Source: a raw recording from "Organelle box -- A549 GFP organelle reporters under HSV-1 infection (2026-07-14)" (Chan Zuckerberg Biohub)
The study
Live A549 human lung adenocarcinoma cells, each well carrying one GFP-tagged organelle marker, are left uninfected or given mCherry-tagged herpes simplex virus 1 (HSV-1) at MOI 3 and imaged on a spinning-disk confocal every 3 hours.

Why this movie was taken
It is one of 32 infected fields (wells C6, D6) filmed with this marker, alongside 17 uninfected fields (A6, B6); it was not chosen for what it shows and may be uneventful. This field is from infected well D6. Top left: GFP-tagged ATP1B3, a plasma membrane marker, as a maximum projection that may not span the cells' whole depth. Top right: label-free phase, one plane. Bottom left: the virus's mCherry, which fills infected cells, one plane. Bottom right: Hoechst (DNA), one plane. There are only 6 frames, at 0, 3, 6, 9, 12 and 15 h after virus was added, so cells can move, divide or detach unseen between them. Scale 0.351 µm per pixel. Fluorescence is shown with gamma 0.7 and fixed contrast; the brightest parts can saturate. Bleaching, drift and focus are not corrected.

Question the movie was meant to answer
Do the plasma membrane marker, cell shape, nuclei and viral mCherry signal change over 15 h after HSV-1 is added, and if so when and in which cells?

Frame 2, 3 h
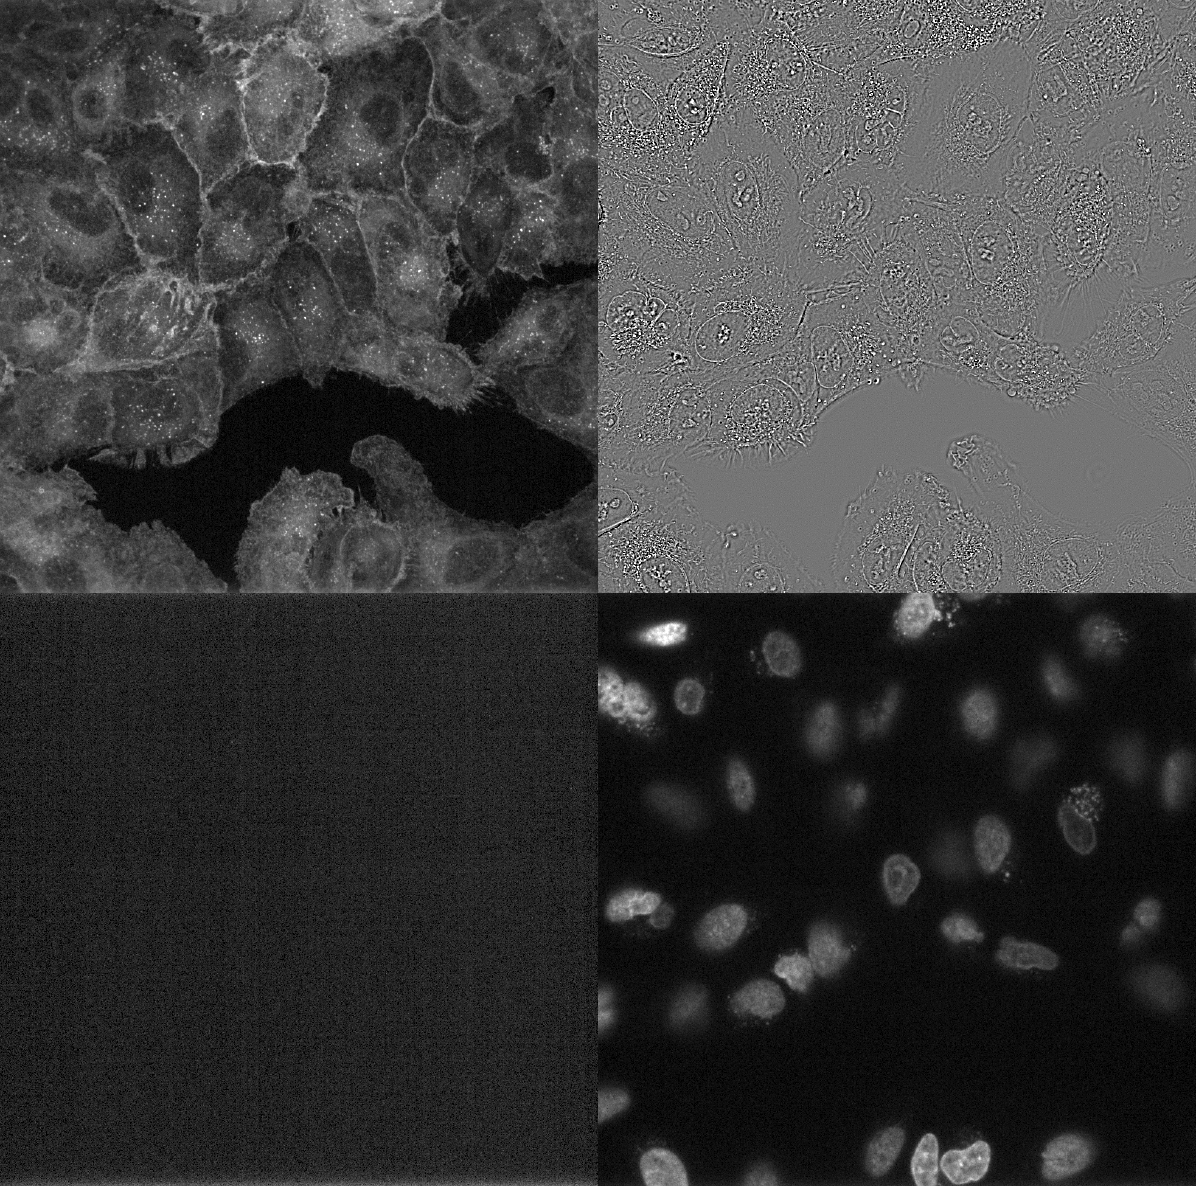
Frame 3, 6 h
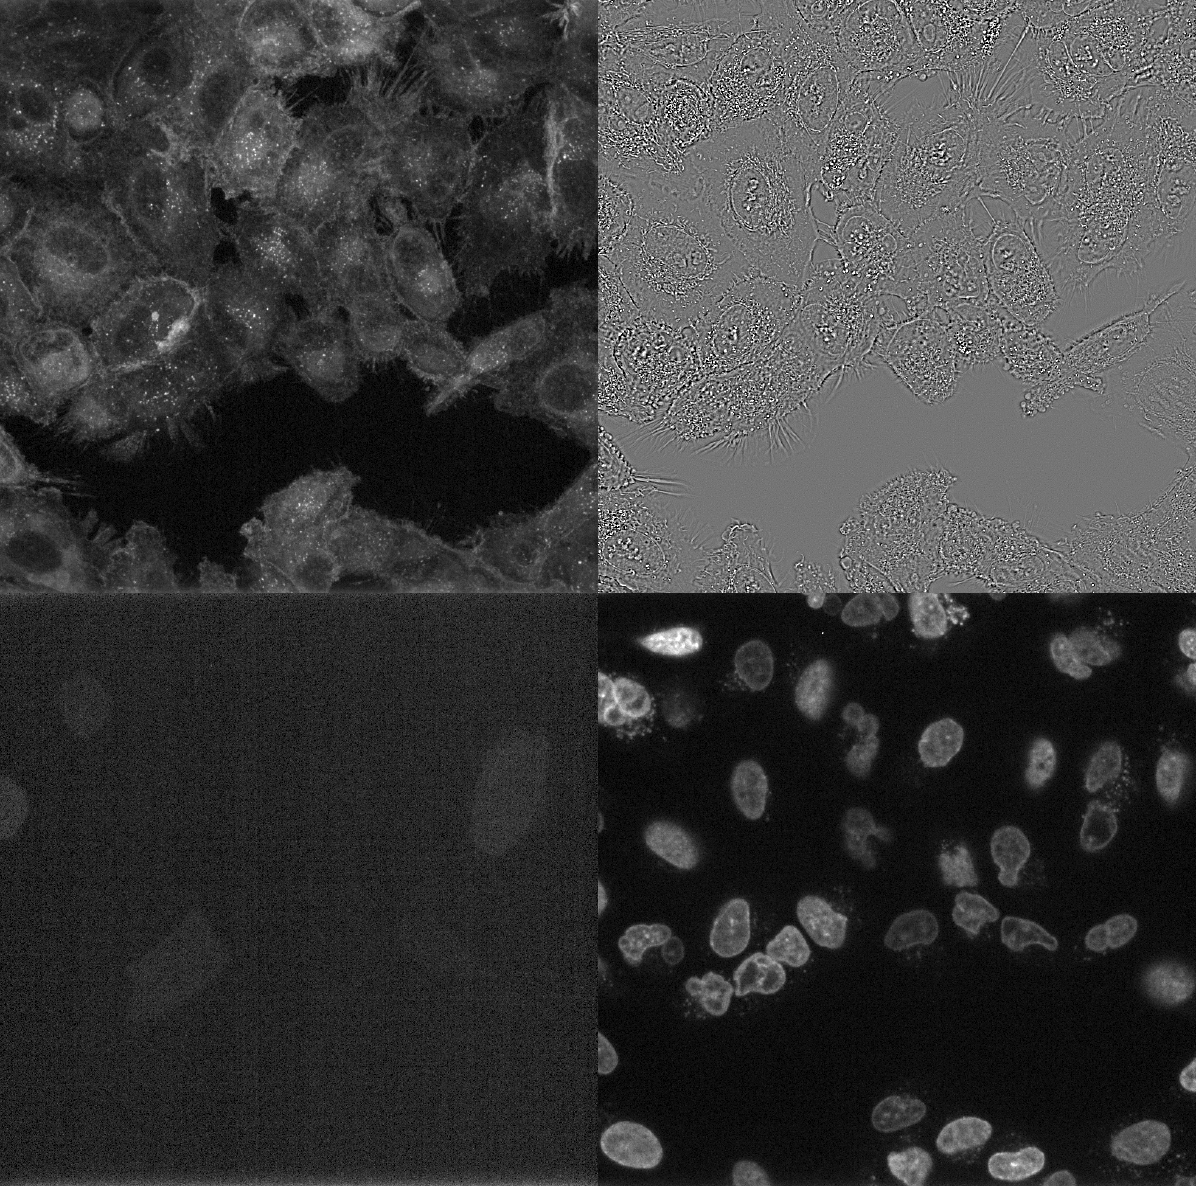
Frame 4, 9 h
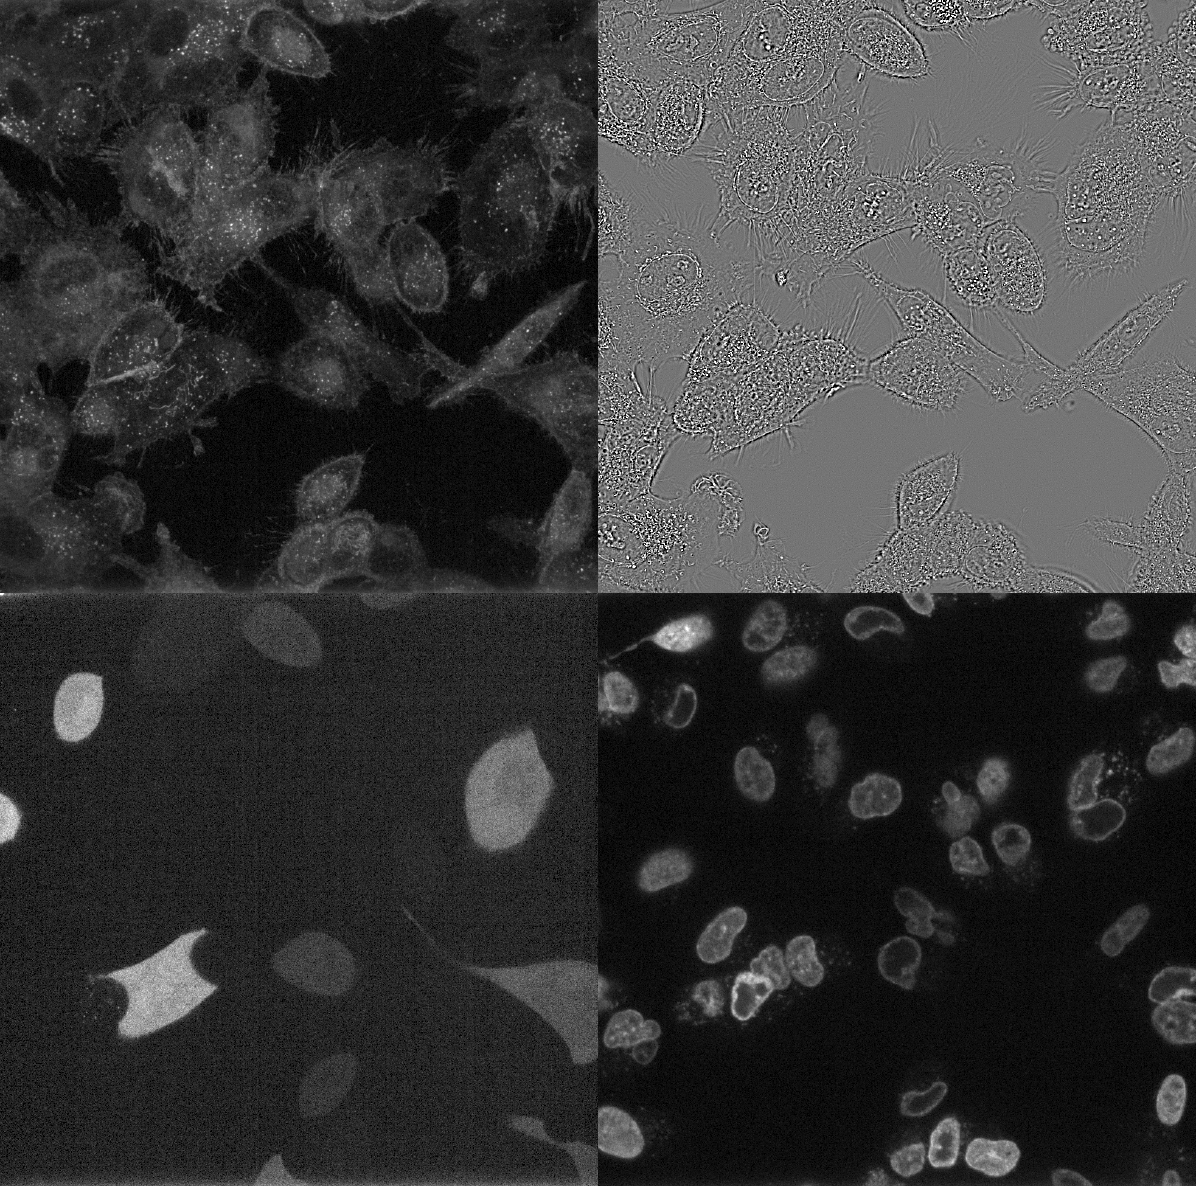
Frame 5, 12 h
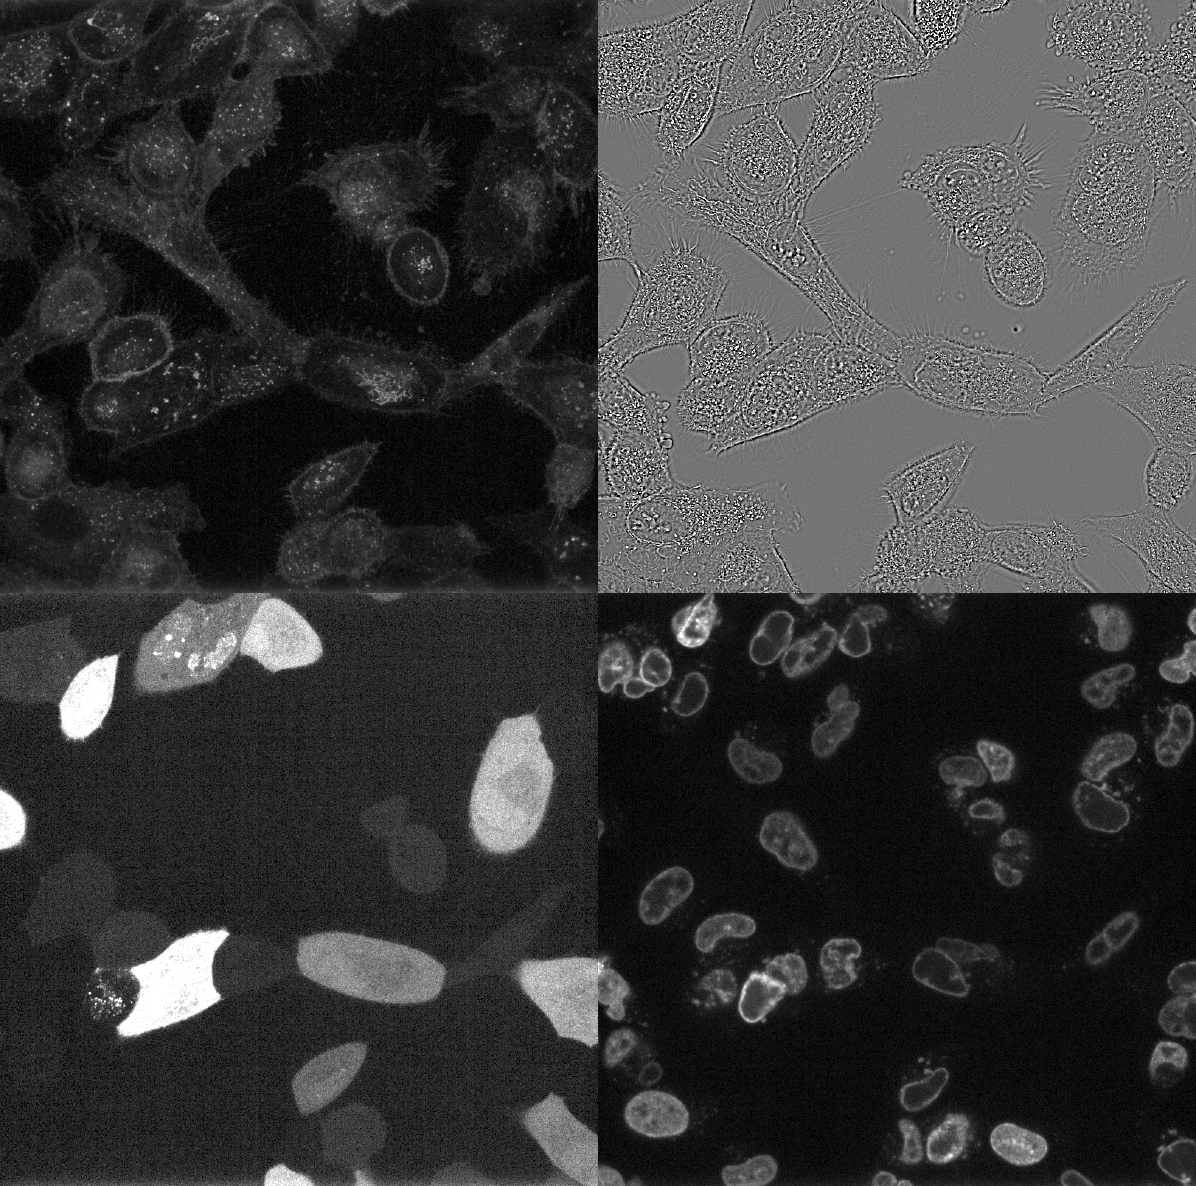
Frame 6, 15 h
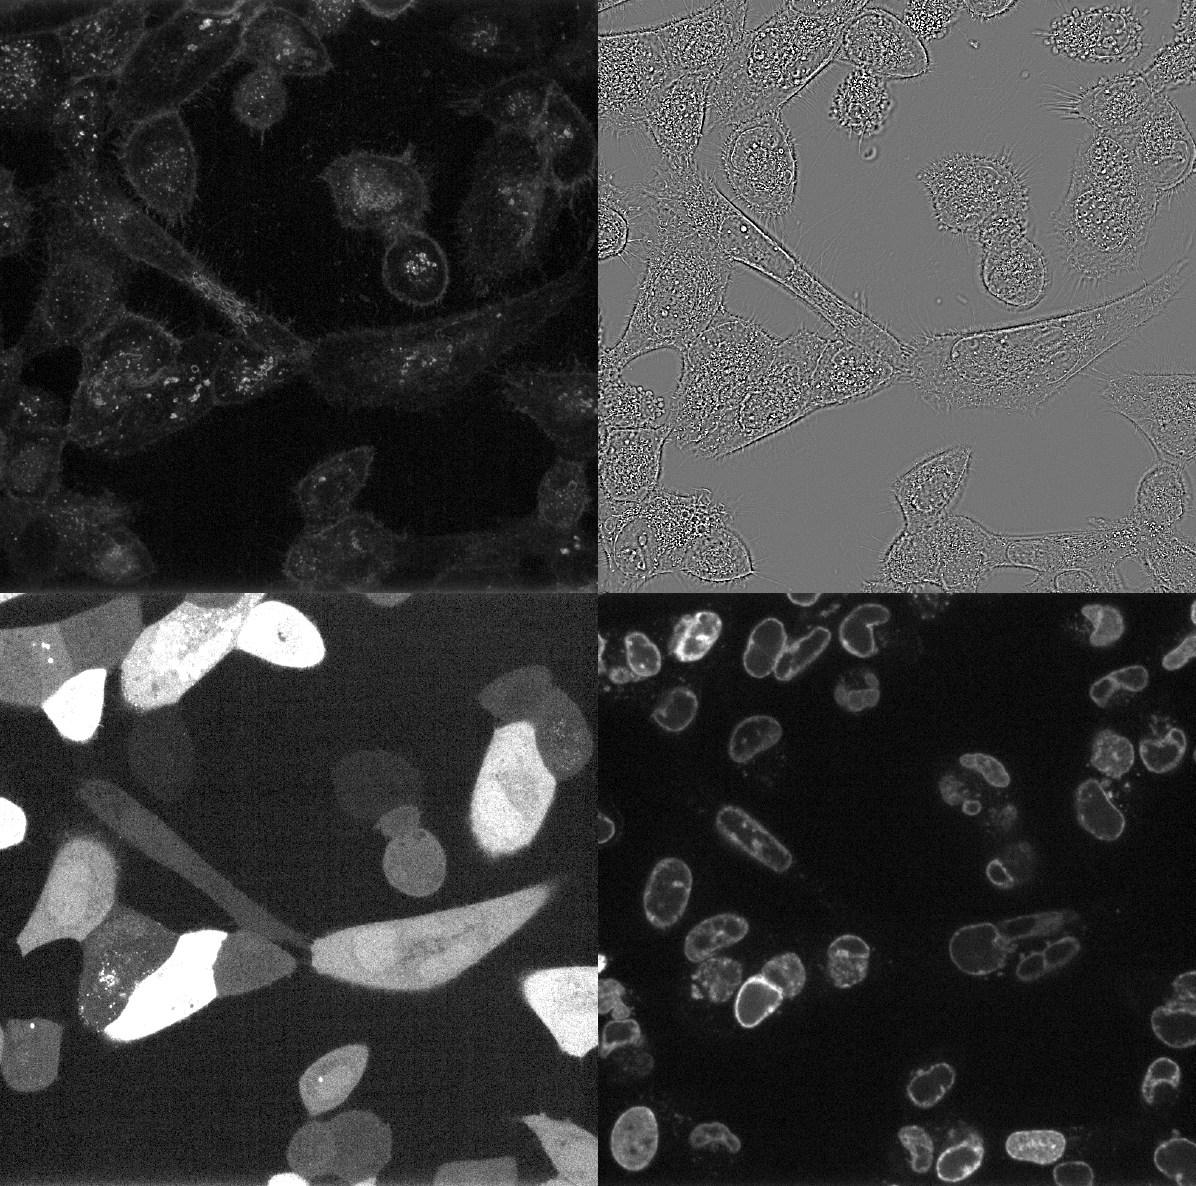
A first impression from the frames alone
MCherry puncta accumulate in a dark neighbour before its cytoplasm turns positive. Seen: at 9 h the small cell has a few mCherry specks on a dark cytoplasm, at 12 h many bright puncta, and at 15 h diffuse mCherry plus remaining puncta. Soluble reporter made by the cell itself would normally fill the cytoplasm first. Inference: the cell probably took up pieces or vesicles of its infected neighbour into endosomes or lysosomes (mCherry resists acid and proteolysis). This could be clearance of infected material, a route of virus delivery, or both. Its later diffuse signal may come from fusion with a faint neighbour or from its own infection.

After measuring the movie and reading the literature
Red viral reporter spots in faintly infected cells
A cell beside a brightly infected one does fill with red spots, but it is already faintly red all over when the spots become plentiful, and similar spots arise in infected cells with no much brighter neighbour in view, so the spots are more likely the cell's own red reporter than material taken from its neighbour, although this was not directly tested.

What was not tested comes first: there is no lysosome marker, no labelled donor and recipient, one mCherry plane and three hours between frames. Origin of the specks is therefore inferred.

The first reader saw a dark cell against the brightest HSV-1 expresser fill with red specks before turning red, and inferred uptake of donor material. The specks are real; the darkness mostly is not.

Strict peaks in this one cell number 0, 3, 18 and 9 at 6, 9, 12 and 15 h, with virtually none expected from noise. They lie within its GFP outline, mostly outside the nucleus. Specks occur in 3 of 3 other infected movies and 0 of 2 uninfected ones.

With display gamma undone and specks masked, the cell is at background at 6 h, marginally above it at 9 h and twice background at 12 h, nucleus included (119 against 62), matching its speck-free upper neighbour (123). The 12 h signal rises away from the donor, opposite to glare. Only at 9 h is the order undecided. None of 10 comparison cells had strong specks over background-level cytoplasm.

Is a bright donor needed? In 9 of 10 comparison cells the nearest cell at least twice as bright is over 14 µm away, though several were measured after onset and five sit near the field edge. The clearest are two cells at 9 h, one with no such cell nearer than 304 px and one with none in view. Two of two other neighbours of the donor lack specks until 12 h; the upper one has five at 15 h.

Some evidence points the other way. Across tiles, dim areas with specks lie within 15 px of a bright area more often than dim areas without (7 of 15 versus 59 of 307, p 0.018, unadjusted, not independent); the excess is not significant at 40 px, and dense specks can count as bright themselves. The focal cell also has the densest specks measured and the brightest donor. Uptake therefore keeps about 20%.

I favour, at about 65%, the cell's own weak reporter expression with part of the mCherry gathered in vesicles. Self-made mCherry forming LC3B-positive puncta is the nearest opened precedent, and lysosomal accumulation is stated in a check. These images do not identify the vesicles: shift tests found no overlap with GFP or Hoechst specks here or in five other cells. HSV-1 microvesicle uptake is documented only with isolated vesicles among what I opened. Late fusion with the upper cell remains possible but unproven.

The record has no paper and does not mention puncta. The practical message is a caution: specks in this dataset are not by themselves evidence of transfer between cells.

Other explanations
1. Uptake of donor fragments or vesicles (first reader's reading), about 20%. For: contact with the brightest cell, densest puncta, specks at 9 h while diffuse signal is marginal, tile excess within 15 px (7 of 15 versus 59 of 307). Against: puncta in cells without a much brighter cell in view, 2 of 2 other contacts of the donor lacking them to 12 h, diffuse signal present when specks are plentiful. Not excluded for this cell.
2. Viral assembly sites or aggregates of the cell's own reporter, about 9%. For: only infected cells; no organelle overlap. Against: the record says mCherry fills cells. The construct is not stated.
3. Donor processes or debris above or below, about 5%. For: one mCherry plane. Against: specks spread through the cell's outline over two frames and recur in separated cells.
4. Bleed-through or autofluorescence, below 1%: absent at 0-6 h and in uninfected controls.
Later fusion with the upper cell: about 35%, separate question. For: GFP rim weaker at 15 h (peak 129 versus 182 at 12 h), mCherry continuous, puncta on the upper side. Against: another neighbour reaches the same level (221 versus 208 and 218), so equal brightness shows nothing.

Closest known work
PMC13399571 (passages opened), nearest: mCherry expressed in HeLa and HepG2 forms puncta with LC3B and is reported to enter lysosomes. Same: self-made mCherry as puncta beside diffuse signal. Differs: transfected, no virus.
PMC9278655 (passages opened): states that mCherry shows lysosomal accumulations, citing Laviv 2016 (not opened). Differs: neurons, no infection.
PMC5923088 (passages opened): microvesicles from HSV-1-infected HOG cells are endocytosed and infect CHO cells. Precedent for uptake; differs in isolated vesicles and endpoint imaging.
PMC3312246 (not opened, abstract): phagocytosis-like herpesvirus entry in ocular cells; virus, not neighbour material.
PMC5962101 (passages opened): HSV-1 spread and syncytia; bears only on fusion.
Left as new: only that such puncta occur with a HSV-1 mCherry reporter in A549, sometimes beside very faint diffuse signal.

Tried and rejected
Shift test of puncta against GFP and Hoechst specks: nothing above shifted controls in the focal cell at 9, 12 or 15 h or in five other punctate cells; it had no positive control, so it excludes little. Equal brightness as proof of fusion: rejected. Raw peak counts per field not used as a rate because of edges and noise inside bright cells. Tile association: went partly against my reading and is reported as such; too few punctate tiles (15) and non-independent. Restricted to fainter tiles (78-130) it has only 2 punctate tiles and is uninformative.

